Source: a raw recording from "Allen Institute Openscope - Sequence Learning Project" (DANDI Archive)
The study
Head-fixed mice on a running wheel passively watch three 2 s greyscale natural movie clips (A, B, C) while multi-plane two-photon imaging records four visual cortical areas at two depths each. Training sessions repeat the fixed order A-B-C for 50 min, then give 20 min of random order; random-order sessions with a grey screen come before and after training.

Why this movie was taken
It is one of many recordings in the collection, not chosen for what it shows. Awake male mouse 680787 (101 days, Cux2-CreERT2;Camk2a-tTA;Ai93 GCaMP6f), posteromedial visual cortex (PM), 171 µm deep, 34 min into a training session (repeats 341-351 of 500; one earlier training session on record). GCaMP6f in upper-layer excitatory neurons brightens when a cell fires. Left: fluorescence. Right: same field as dF/F against each pixel's median in this clip, 0% black to +30% white; flickering speckle is noise. 142 frames over 59.26 s, about 0.42 s apart, each averaging 4 raw frames, so brief events are blurred; smoothed, motion-corrected by the authors. Pixel 1.21 µm. A starts at 0.8 s, B at 2.8 s, C at 4.8 s, and so on every 2 s without gaps. Recorded running speed is 0 throughout.

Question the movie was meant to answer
Do cortical neurons come to predict a learned sequence, and is any such prediction common to several areas? Here: which cells brighten, when, and is there any relation to the clips?

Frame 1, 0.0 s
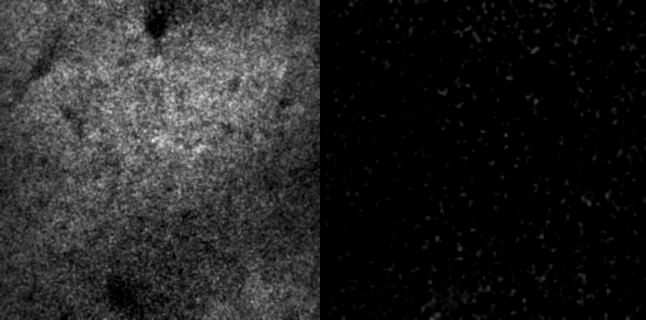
The tissue is layer 2/3 of the posteromedial visual area, a higher visual area that receives input from primary visual cortex and other cortical and thalamic sources. Its Cux2-lineage excitatory neurons carry GCaMP6f: spikes open voltage-gated calcium channels, calcium binds the sensor, and the cell brightens within roughly a hundred milliseconds, then fades over several hundred. The raw fluorescence is a fine haze, probably mostly dendrites and axons with weakly lit cell bodies among them, while blood vessels crossing the plane contain no sensor and leave dark gaps.

The experiment asks whether hundreds of A-B-C repeats teach these cells the order, so that activity would come to reflect the expected next clip. Because the order never changes here, a response locked to one clip could be visual drive or anticipation, and this stretch alone cannot separate them.

The population is now unusually quiet. The previous repeat's clip C is still playing, with A due at 0.8 s, yet the diffuse signal lies about 3% below its median and dF/F holds only faint, scattered specks at noise level. Sparse firing is typical of upper-layer neurons in other recordings, and the mouse is stationary, so locomotion-related drive is probably low. Isolated spikes could still go undetected: in cell-attached recordings from this mouse line only about 40% of single spikes were detected even at high magnification (PMC8060029).

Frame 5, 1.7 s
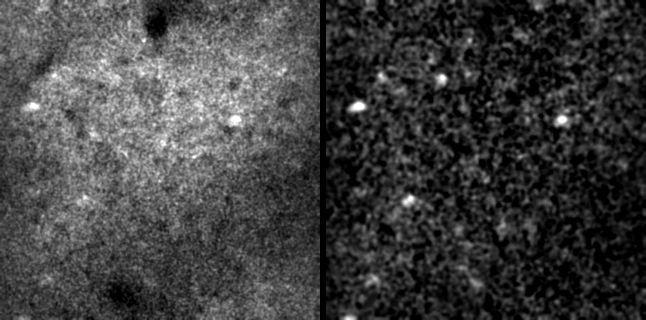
The population moves from sparse, brief firing into a broader active phase about a second into clip A. Late in the previous clip C, two cells flash at 0.4 s and are back in the noise by 0.8 s, consistent with a few spikes each rather than sustained discharge. After A starts, the diffuse signal between cells climbs from about 2% below its median at 0.8 s to slightly above it at 1.3 s and about 4% above it at 1.7 s. One soma lights briefly at 1.3 s, and then several different, widely separated cells brighten together at 1.7 s, two of them strongly enough to stand out in raw fluorescence.

Summed calcium in many labelled dendrites and axons probably drives the diffuse rise. Visual drive by A, an arousal change or spontaneous activity could all explain it. The pattern of vessels and resting cells stays the same, so brain motion is an unlikely cause. One repeat cannot show locking to A.

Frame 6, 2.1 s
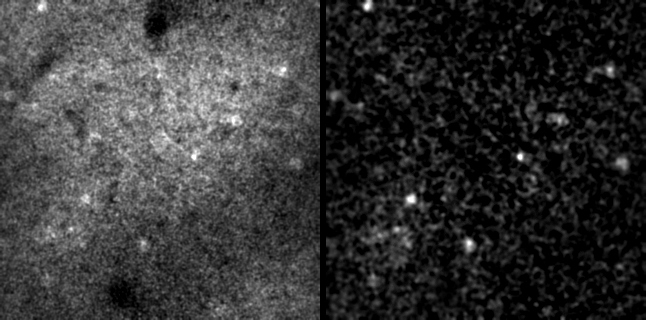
The active set turns over within clip A: most cells that lit at 1.7 s have stopped firing, and others have taken their place. The strongest cell, near the edge of the field, falls to about a quarter of its signal within one frame. Another bright soma is reduced to a weak, diffuse glow, as expected if a short burst ended and GCaMP6f released its calcium. One cell stays bright, so it probably kept firing or fired again. Several scattered spots newly appear; the smallest, sharpest one could be a dendrite or the edge of a soma.

The diffuse signal drops across most of the field while a local patch rises, so the "broader active phase" was brief. Sequential responses to changing content in A could produce this handover, as could spontaneous firing. Losses this fast need no movement of the tissue: transients here commonly lose about two thirds of their signal in one frame, and vessels and resting cells look unchanged. B is still 0.7 s away; anticipation cannot be judged from one repeat.

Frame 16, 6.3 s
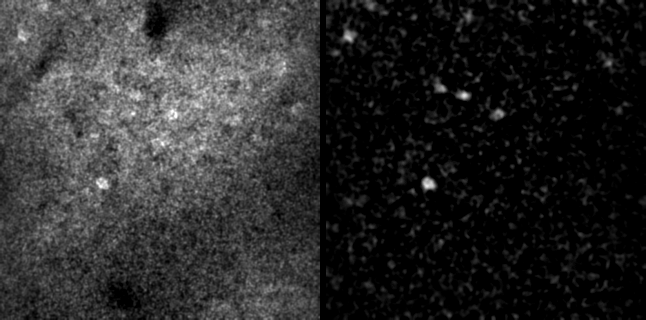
Firing in PM arrives as short bursts in small, changing groups of cells, separated by quieter moments. The soma left with a weak glow at 2.1 s is intense again at 2.5 s, still in A, and stays bright at 2.9 s with a second cell about 50 µm away, so its firing began before B. By 3.4 s almost every cell is dim, then a new scattered set fires at 4.2 s. At 4.6 s, in the last moments of B, two adjacent somata about 17 µm apart light strongly together.

Another cell links the two clips: it is strong late in B, weak at 5.0 s just after C starts, and strong again at 5.5 s, so it probably fired two bursts. It is dark by 6.3 s, so tuning to B alone is unlikely. A different soma now dominates, its signal ring-like because GCaMP6f is largely excluded from the nucleus.

Diffuse signal is now low although several somata fire, so broad input and individual spiking need not rise together. Whether these cells prefer any clip awaits later repeats.

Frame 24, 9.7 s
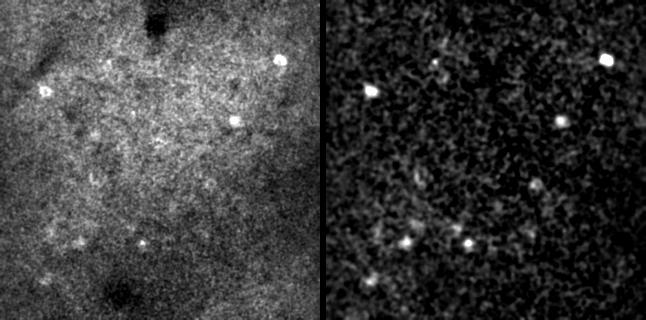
PM produces its strongest synchronous burst so far about 0.9 s into B: at 9.7 s three widely separated somata become bright enough to stand out in raw fluorescence, with several weaker cells alongside. One of the three, near the field's edge, had flickered weakly at 6.7 s in late C and was glowing again at 9.2 s, so it probably went from a few spikes to a burst. The other two were silent at 9.2 s. One of these is the soma that was bright from late A into B around 2.5-2.9 s. The diffuse signal rose at 9.2 s too, much like the active phase early in A at 1.7 s. Because such a phase now falls in B, a shared input or arousal fluctuation is as plausible as clip drive.

The soma that dominated late C is dark at 6.7 s, bright again 0.8 s into A, then dark at 8.0 s. A different cluster fires at 8.4 s, late in A. Losses this complete within 0.4 s are expected when a brief burst ends, because GCaMP6f fades over a few hundred milliseconds.

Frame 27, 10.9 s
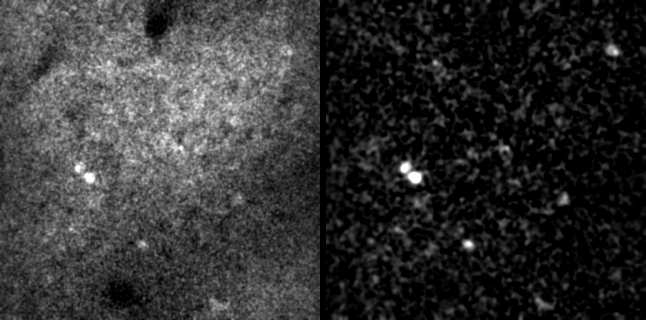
PM's synchronous burst breaks up into a relay of different cells, ending with two adjacent somata as B gives way to C (10.8 s). Two of the three strongest cells at 9.7 s stay lit at 10.1 s, fall to about a third by 10.5 s and are dark by 10.9 s. The third nearly vanishes at 10.1 s, then partly returns, as a second burst would produce. Meanwhile a soma that was only a weak ring at 9.7 s peaks at 10.1 s and fades again. One small, compact source stays lit throughout, so it probably kept firing.

One of the adjacent somata brightens at 10.5 s, beside a faint partner, and both are intense at 10.9 s. The first therefore probably began firing before C appeared, and even the second had little time for C-driven input. They are the same two cells that lit together at 4.6 s, also in the last moments of B. This second coincidence supports a response locked to the end of B, although late-B content, shared local input and anticipation of C would look the same in a fixed order.

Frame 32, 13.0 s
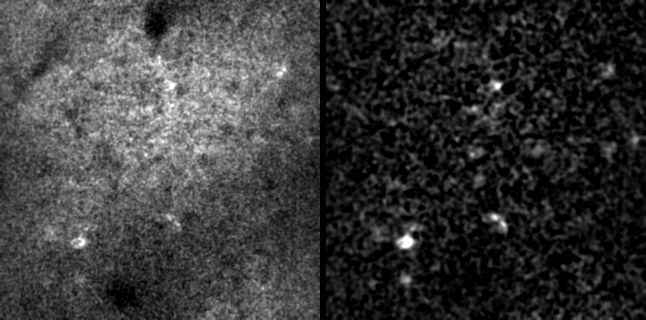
PM's two adjacent somata sustain their activity about 1 s into clip C, then switch off as firing passes to other cells around A's onset (12.8 s). Both stay intense through 11.8 s. At 12.2 s one is dark and its partner still partly lit, and both are at noise by 12.6 s. Repeated spiking probably kept calcium high, since GCaMP6f would fade noticeably over that time. C may have prolonged firing that began before it, but shared local input could also do so.

Diffuse signal is lowest at 11.8 s, while the pair is still bright, so local firing again need not follow broad input. It recovers by 12.6 s, before A. A curved source, probably part of one soma's rim or two touching cells, lights at 12.6 s and persists. A ring-like soma becomes the brightest at 13.0 s, and a compact soma lights with it. The compact one also flashed weakly at 7.1 s, 0.3 s into the previous A, so it may respond at A's onset.

One cell appears at 11.3 s, fades at 11.8 s and returns at 12.2 s, probably in separate bursts.

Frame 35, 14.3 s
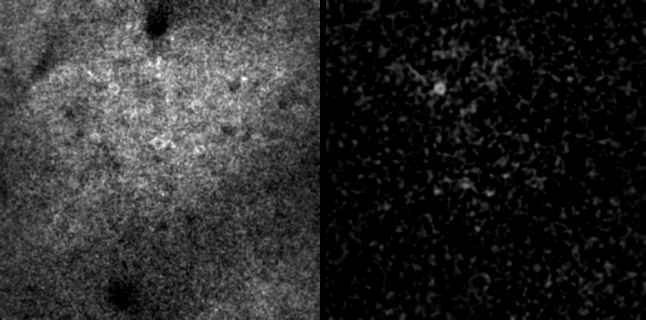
PM slides from a multi-cell active state into near-silence during clip A. The ring-like soma brightest at 13.0 s is dimmer at 13.4 s and reduced to a weak smear by 13.9 s. This stepwise fading fits calcium clearance after a burst, whereas the curved source disappears within one frame and had probably fired less. The compact soma that lit at A's onset stays lit through 13.9 s, probably from repeated spiking, and a new cell flashes then. Both are lost or nearly so at 14.3 s, when one weakly active soma remains, its ring shape reflecting sensor-free nucleus.

Diffuse signal dips, partly recovers at 13.9 s and falls again. Several other ring-shaped somata now look crisp in raw fluorescence with little dF/F, so they are probably resting cells that stand out because the haze around them has dimmed.

About 0.9 s into the first A, many cells fired together; this A lacks a comparable burst. That weakens A as a reliable driver of synchronous firing, although individual cells could still be tuned to it.

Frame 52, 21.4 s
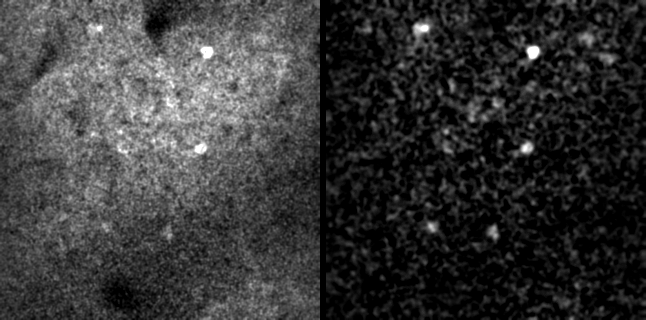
PM gathers different scattered ensembles in two successive B clips, while individual cells begin to repeat their timing. About 0.8 s into B, at 15.6 s, three separated somata are bright with little diffuse signal. A larger group forms at 16.4 s, late in B: three cells are intense, weaker ones join and diffuse signal rises. One of them stays intense as C begins (16.8 s), so its firing started in B. Almost none are active at 17.7 s.

At 18.9 s, just as A begins, the compact soma that lit at 13.0 s is intense with two others, having been silent before the onset. Three As in a row have now recruited it, the second of the three weakly preceded at 7.1 s, so drive at A's onset is more plausible than chance. Late A is nearly silent at 20.2 s, but at 20.6 s a soma fires that was also active 1.6 s into A at 8.4 s.

Three somata are already intense at 21.0 s, just after B starts; two persist at 21.4 s as other cells and the diffuse signal rise. The lowest of the 15.6 s trio is active again, though more weakly, but the strongest cells differ. Clip drive may therefore act on single cells, with variable gain, more than on the population as a whole.

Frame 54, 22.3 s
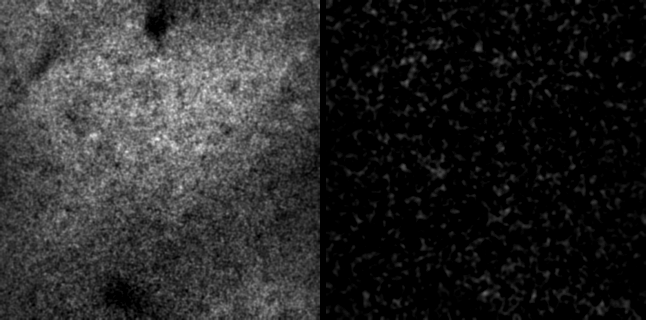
PM falls from a scattered ensemble into one of its quietest states while clip B is still playing. Every soma that stood out at 21.4 s, including the one strong enough to dominate raw fluorescence, is at or near noise at 21.9 s, when only faint spots remain, none matching the strongest cells. By 22.3 s these are gone too, and the diffuse signal has dropped in two steps across the field, to about 1% below its median.

Spiking and broad input therefore subside together, unlike several earlier moments when they diverged. A shared withdrawal of input or a fall in arousal is plausible. The brightest soma had already been intense at 21.0 s, and its loss within a frame fits GCaMP6f clearing after the burst ended.

At 22.3 s, 1.5 s into B, PM lacks the set that fired at about this phase of the first B (4.2 s), further weakening B as a reliable population driver. No build-up toward C is visible, but C is still 0.5 s away, and the adjacent pair began only about 0.3 s before C in its repeat.

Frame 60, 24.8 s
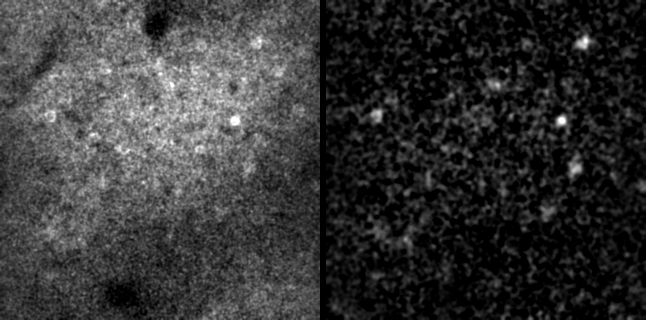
PM recovers from its quiet state with two brief waves of firing across clip C, and the second builds before A can have driven it. At 22.7 s almost no cell is active. At 23.1 s, about 0.3 s after C begins, a soma near the field's edge fires strongly and another weakly. By 23.5 s the first is nearly dark, the second is intense and a third, which also fired in B at 21.4 s, has joined. At 24.0 s only a faint trace of the third remains.

The edge soma fires again at 24.4 s beside a new compact cell. That cell brightens further at 24.8 s, while other scattered somata appear and diffuse signal rises broadly.

This wave began about 0.4 s before A, so late-C drive, spontaneous or arousal-linked input, or anticipation could explain it. One participant behaves differently: the compact soma that lit just after A's onset at 13.0 and 18.9 s, and weakly at 7.1 s, is silent at 24.4 s and faintly lit at 24.8 s as A arrives. Its repeated timing favours drive by A's first moments over the general wave.

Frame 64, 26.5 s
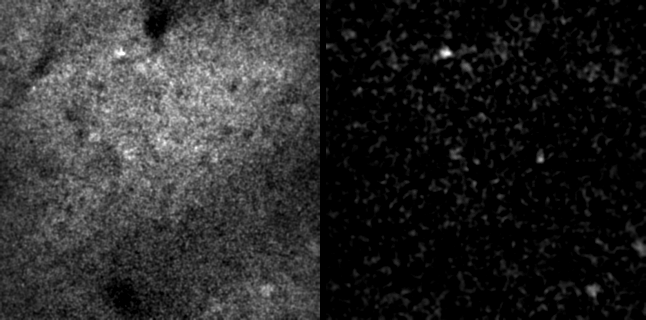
PM passes activity through a rapidly changing set of cells in the first half of clip A, then quiets toward its end. At 25.2 s, 0.4 s into A, the compact cell from late C is much weaker in dF/F, while the soma faintly lit at onset becomes the brightest. It is the cell that fired just after A's onset at 13.0 and 18.9 s, so three consecutive As have now recruited it strongly. At 25.6 s two different somata dominate and diffuse signal rises again, but it falls by 26.1 s and is lowest at 26.5 s, when one cell fires strongly with only a few weak ones. That cell also fired late in A at 8.4 and 20.6 s, so a second fixed phase of A is emerging.

One of the 25.6 s somata dims in steps over 0.8 s, as calcium clearance after a burst would predict. The onset soma instead drops and partly returns at 26.1 s, probably through renewed spiking.

The diffuse rise about 0.8 s into A resembles 1.7 s, but the third A lacked a comparable burst. Single cells therefore follow A more reliably than the population does.

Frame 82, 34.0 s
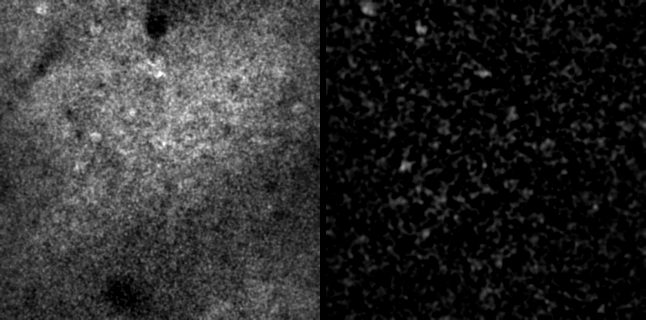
PM produces another synchronous burst in clip B, then returns to sparse firing by a few cells, several of which are now familiar. At 27.7 s, 0.9 s into B, three separated somata are bright, weaker ones join them, and diffuse signal rises across the field. Clusters also appeared 0.6-0.9 s into the previous three Bs, so partial clip drive onto a varying set of cells is plausible, although the first B was quiet at a similar phase. One of the three repeats its phase: it fired at 21.4 s, fires again at 33.6 s and lingers at 34.0 s, each time 0.6-1.2 s into B, which makes B tuning likely.

The burst is gone by 28.2 s. An edge soma fires intensely 0.6 s into C (29.4 s) and fades over two frames. One strong and one weaker soma are active late in C at 30.3 s; the weaker is the ring-like cell that dominated late C at 6.3 s. The A-onset cell lights again at 31.1 s, 0.3 s into A, before an edge cell dominates at 31.5 s, without the diffuse rise seen in some earlier As. The late-A cell flashes weakly at 32.4 s.

A single compact soma is bright at B's onset (32.8 s). By 34.0 s only weak cells remain.

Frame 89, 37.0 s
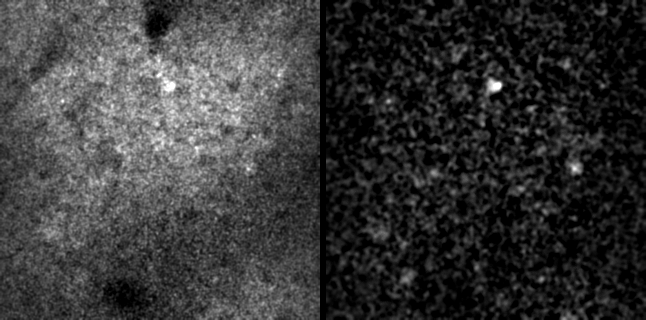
PM passes from one dominant cell late in clip B to another in C, then enters a broader active phase as A arrives. A soma already weakly lit at 34.0 s fires strongly at 34.5 s, 0.3 s before C. It is one of the adjacent pair from 4.6 and 10.9 s, now without its partner, so the end of B recruits it again although co-firing is not obligatory. It is weaker at 34.9 s and at noise by 35.3 s, so C did not sustain it as it seemed to after 10.9 s. Late-B drive and anticipation of C remain equally possible.

The ring-like soma active late in C at 6.3 and 30.3 s peaks 1.3 s into C (36.1 s) and fades over the next two frames. This graded loss fits calcium clearance after a short burst, and the recurrence suggests a C response. A weaker ring-shaped cell lingers through 36.6 s.

Diffuse signal is lowest at 36.6 s, then rises broadly at 37.0 s with two widely separated cells, one intense. These are not new: the intense one has lit just after A's onset in every repeat since 13.0 s, and its partner joined it at 18.9 and 24.8 s. A small group of cells therefore appears locked to A's first moments, with strength varying between repeats.

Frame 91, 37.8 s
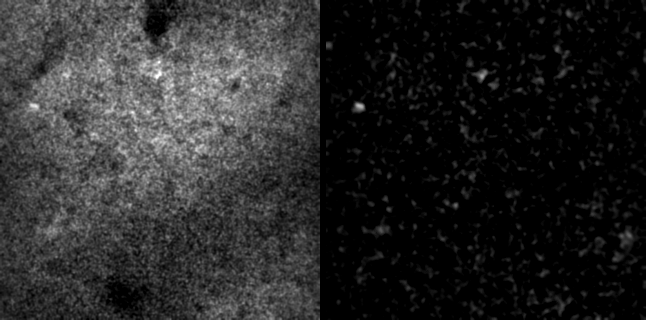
PM's broader active phase at A's onset collapses within about 0.8 s, leaving a few cells firing in turn. Diffuse signal drops at 37.4 s and again at 37.8 s, so broad input has probably subsided by 1.0 s into A. Diffuse rises came about 0.8 s into A at 1.7 and 25.6 s, so this timing argues against a fixed clip-locked wave.

The strongest soma at 37.0 s dims at 37.4 s and is near noise by 37.8 s, as calcium clearance after a burst would predict. Its distant, weaker partner fades to near noise within one frame, and another soma flashes only at 37.4 s; both fit single short bursts.

A cell near the field's edge instead builds from weak to dominant as the diffuse signal falls, probably through continued spiking. It is not the edge cell that dominated the previous A at 31.5 s, but it matches the strongest edge cell 0.9 s into the first A (1.7 s), which hints at tuning to this part of A with many missed repeats. A weaker spot at 37.8 s is probably a neighbour of the fading soma.

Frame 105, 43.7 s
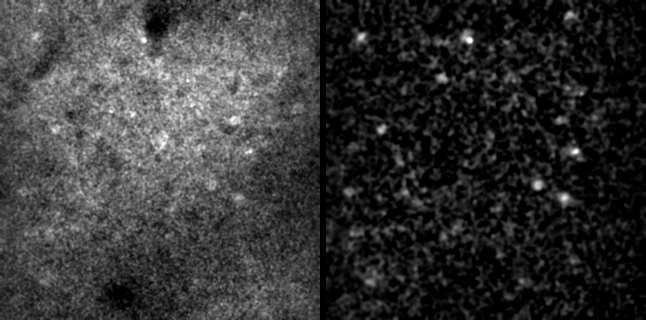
PM fires an intense burst in clip B, nearly falls silent in C, then enters a broad active phase in A. Late in A one soma fires strongly at 38.2 s, and at 38.7 s the late-A cell fires again, as it did at 8.4, 20.6 and 26.5 s. At 39.9 s, 1.1 s into B, two somata about 20 µm apart and a third farther away are bright in raw fluorescence, and the brightest saturate the dF/F scale, so each probably fired many spikes. Their proximity could reflect shared input. The mid-B cell seen at 21.4, 27.7 and 33.6 s is lit again beside them. The distant soma stays intense at 40.3 s, but all three are weak or dark by C's onset (40.8 s), when one other soma is lit; only weak, diffuse spots remain at 41.6 s.

Clusters have now appeared in mid-B in most repeats, but their strongest cells differ, so single recurring cells are better evidence of B drive than the clusters.

Three other somata light in the frame spanning A's onset (42.9 s), so late C or A's first moments could have driven them. By 43.7 s, 0.9 s into A, they have given way to at least eight scattered, moderately lit cells, with a field-wide diffuse rise. This resembles 1.7 and 25.6 s, but other As lacked it.

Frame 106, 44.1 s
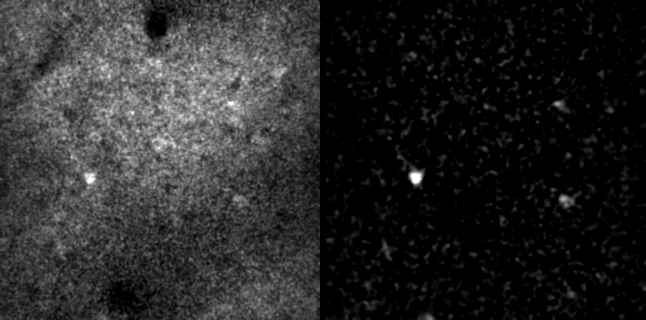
PM's broad active phase in A collapses within one frame, leaving one soma firing hard. By 44.1 s, 1.3 s into A, diffuse signal has fallen from about 2% above to 1.5% below its median and nearly all the scattered cells of 43.7 s are at noise. One soma remains but is dimmer, as a fading transient would be. The new dominant cell was at noise 0.4 s earlier and now saturates dF/F, so it probably fired a burst of several spikes just as broad input subsided. It is one of the adjacent pair that fired from late B into C around 10.9 s, now alone and in A, so it is not tuned exclusively to the B-C transition. A faint thin process seems to run from its tapered body, possibly a dendrite, though noise cannot be excluded. A weaker new cell lights near one that faded, and another at the field's edge.

The same rise and fall followed 1.7 and 25.6 s at similar phases of A, so occasional A-linked input is plausible, but other As lacked it. The scattered cells were only moderately lit, so their joint loss within 0.4 s is what GCaMP6f would show when a shared drive ends.

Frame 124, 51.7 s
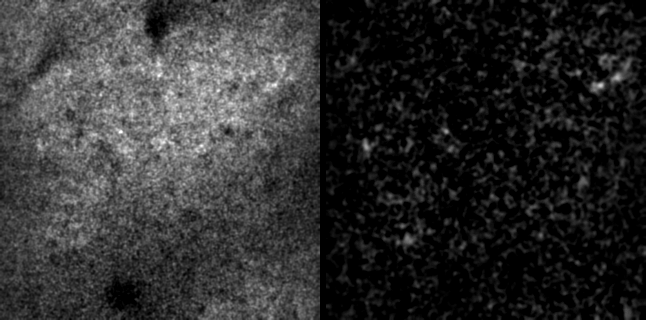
PM moves from isolated, intense bursts to weaker, distributed activity. At 45.4 s, 0.6 s into B, the soma that dominated late A is silent and a close neighbour fires strongly. They are the two members of the adjacent pair, firing 1.3 s apart, so they are not always co-active. A different soma saturates dF/F from 46.2 s to 47.1 s, starting 1.4 s into B and continuing across C's onset, then fades. It had been nearly silent until now, so this is sustained firing that C did not initiate. PM is otherwise nearly silent 1.1 s into C.

Activity returns in A: the A-onset cell fires again at 49.2 s, 0.4 s into the clip, after missing the previous A. Other cells light at 50.0 s, then at 50.4 s the late-A cell fires, as it did in most earlier As. Three separated somata are strong at 50.9 s, as B begins. By 51.7 s, 0.9 s into B, those bright cells are gone and only faint cells remain, grouped mainly near one edge, while diffuse signal stays above its median.

Population bursts do not mark this B at the usual phase, yet single cells keep their places in A. Clip drive therefore looks stronger cell by cell than in the summed activity.

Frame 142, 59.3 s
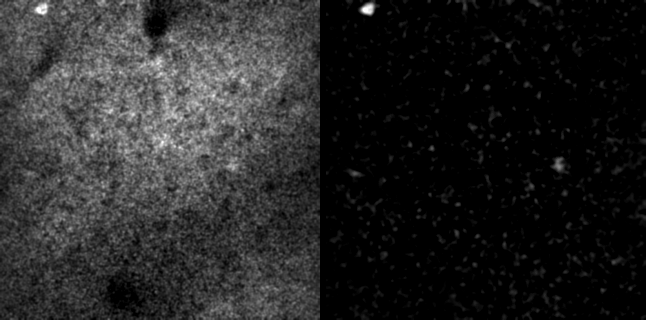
PM ends as it began, with short, strong bursts in a few upper-layer neurons against a weak background. B first gathers many cells at 52.1 and 52.5 s, 1.3-1.7 s after its onset. One soma saturates dF/F at 52.5 and 53.0 s: it is the cell that fired from late B into C at 46.2-47.1 s, so two successive repeats drew it at the same transition. It began in B and is silent by 54.2 s, when diffuse signal is low. A stays weak at 55.5 s, but at 55.9 s, 1.1 s in, one soma is intense that was also bright 0.8 s into A at 25.6 s. Several cells light just before B (56.7 s), the strongest of which fired at the same late phase of A at 14.7 s.

A cluster forms 0.7 s into B (57.6 s), then at 58.0 s two adjacent somata fire intensely. They are the pair from 4.6 and 10.5-11.8 s, not the one at 39.9 s, so this pair now tends to fire from mid-B into C. Both are at noise by 58.8 s. At 59.3 s, 0.4 s into C, an edge soma dominates that was intense at the same phase of C at 29.4 s.

Population bursts come in every clip, but individual cells return at preferred phases with strongly varying gain. A fixed order cannot say whether vision or expectation sets those phases.

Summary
Layer 2/3 excitatory neurons in PM fire sparsely: spikes let calcium in, and GCaMP6f reports short bursts above a diffuse signal, probably from dendrites and axons. Over ten A-B-C repeats, small groups of cells fired between near-silent periods (0.0, 22.3 s). Scattered cells became active together in A (1.7, 43.7 s) and B (9.7, 16.4, 27.7, 39.9, 52.1-52.5 s), usually for less than a second. Beneath this turnover, many cells kept preferred phases. One fired within about 0.4 s of A's onset in seven of ten repeats (7.1, 13.0, 18.9, 25.2, 31.1, 37.0, 49.2 s), another late in A (8.4, 20.6, 26.5, 38.7, 50.4 s), a third in mid-B (21.4, 27.7, 33.6, 39.5 s). Response strength varied greatly and repeats were missed. Two adjacent somata fired together at 4.6, 10.5-11.8 and 58.0 s, and one soma spanned the B-C change twice (46.2-47.1, 52.5-53.0 s). Diffuse signal ranged from about 3% below to 4% above its median. Vessels and resting cells kept the same pattern throughout, so there is no sign that depth shifts beyond a few micrometres produced the bursts; fast losses fit GCaMP6f decay after brief firing.

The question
The movie shows which cells brighten, when, and a clear relation to the clips. About 30 of 141 active sites locked to the 6 s sequence at p < 0.01, where one or two would be expected by chance and 0-3 appeared when other periods were tested. Most preferred A, fewer B and fewest C. The pattern of active cells in a held-out repeat identified the playing clip 84% of the time (chance one third). Summed activity was only weakly related: mid-A and mid-B contained similar numbers of strong events, and the diffuse signal's locking was marginal (p about 0.04). Whether PM predicts the next clip stays open, because the order never changes and cells active before C may follow late B. In the same field one day earlier, with the mouse running, seven locked cells kept their phase within 0.4 s, so timing is not set by stationary arousal. In a random-order recording nine days later, one of these cells fired about 1 s into A after a grey screen or after B. For that cell visual drive suffices, without a learned order. One field says nothing about other areas.

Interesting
1. Cells keep their place in a clip but vary in gain, as in V1, where natural-movie responses are episodes precise in time with unstable gain across weeks (PMC8397750). Attention, adaptation or drowsiness could set the gain here. Locking is secure; the cause of the variation is unknown. Relate each cell's gain to pupil size and to that of other cells in the same repeat.

2. Two somata 17 µm apart fire together near the end of B (4.6, 10.5-11.8, 58.0 s) but also separately (34.5, 44.1, 45.4 s). Shared input, mutual connection or similar tuning could link them. Co-firing is clear, its cause is not. Measure their correlation after removing the clip-locked part, then use paired recordings.

3. Some cells start in late B and continue into C. They may encode the end of B or anticipate C. The timing is seen; anticipation is a guess. Compare the same cells when B is followed by A, B or grey: late-B firing should persist if visual and weaken if it reflects the expected C. For the diffuse signal, also exclude screen light reaching the detector.

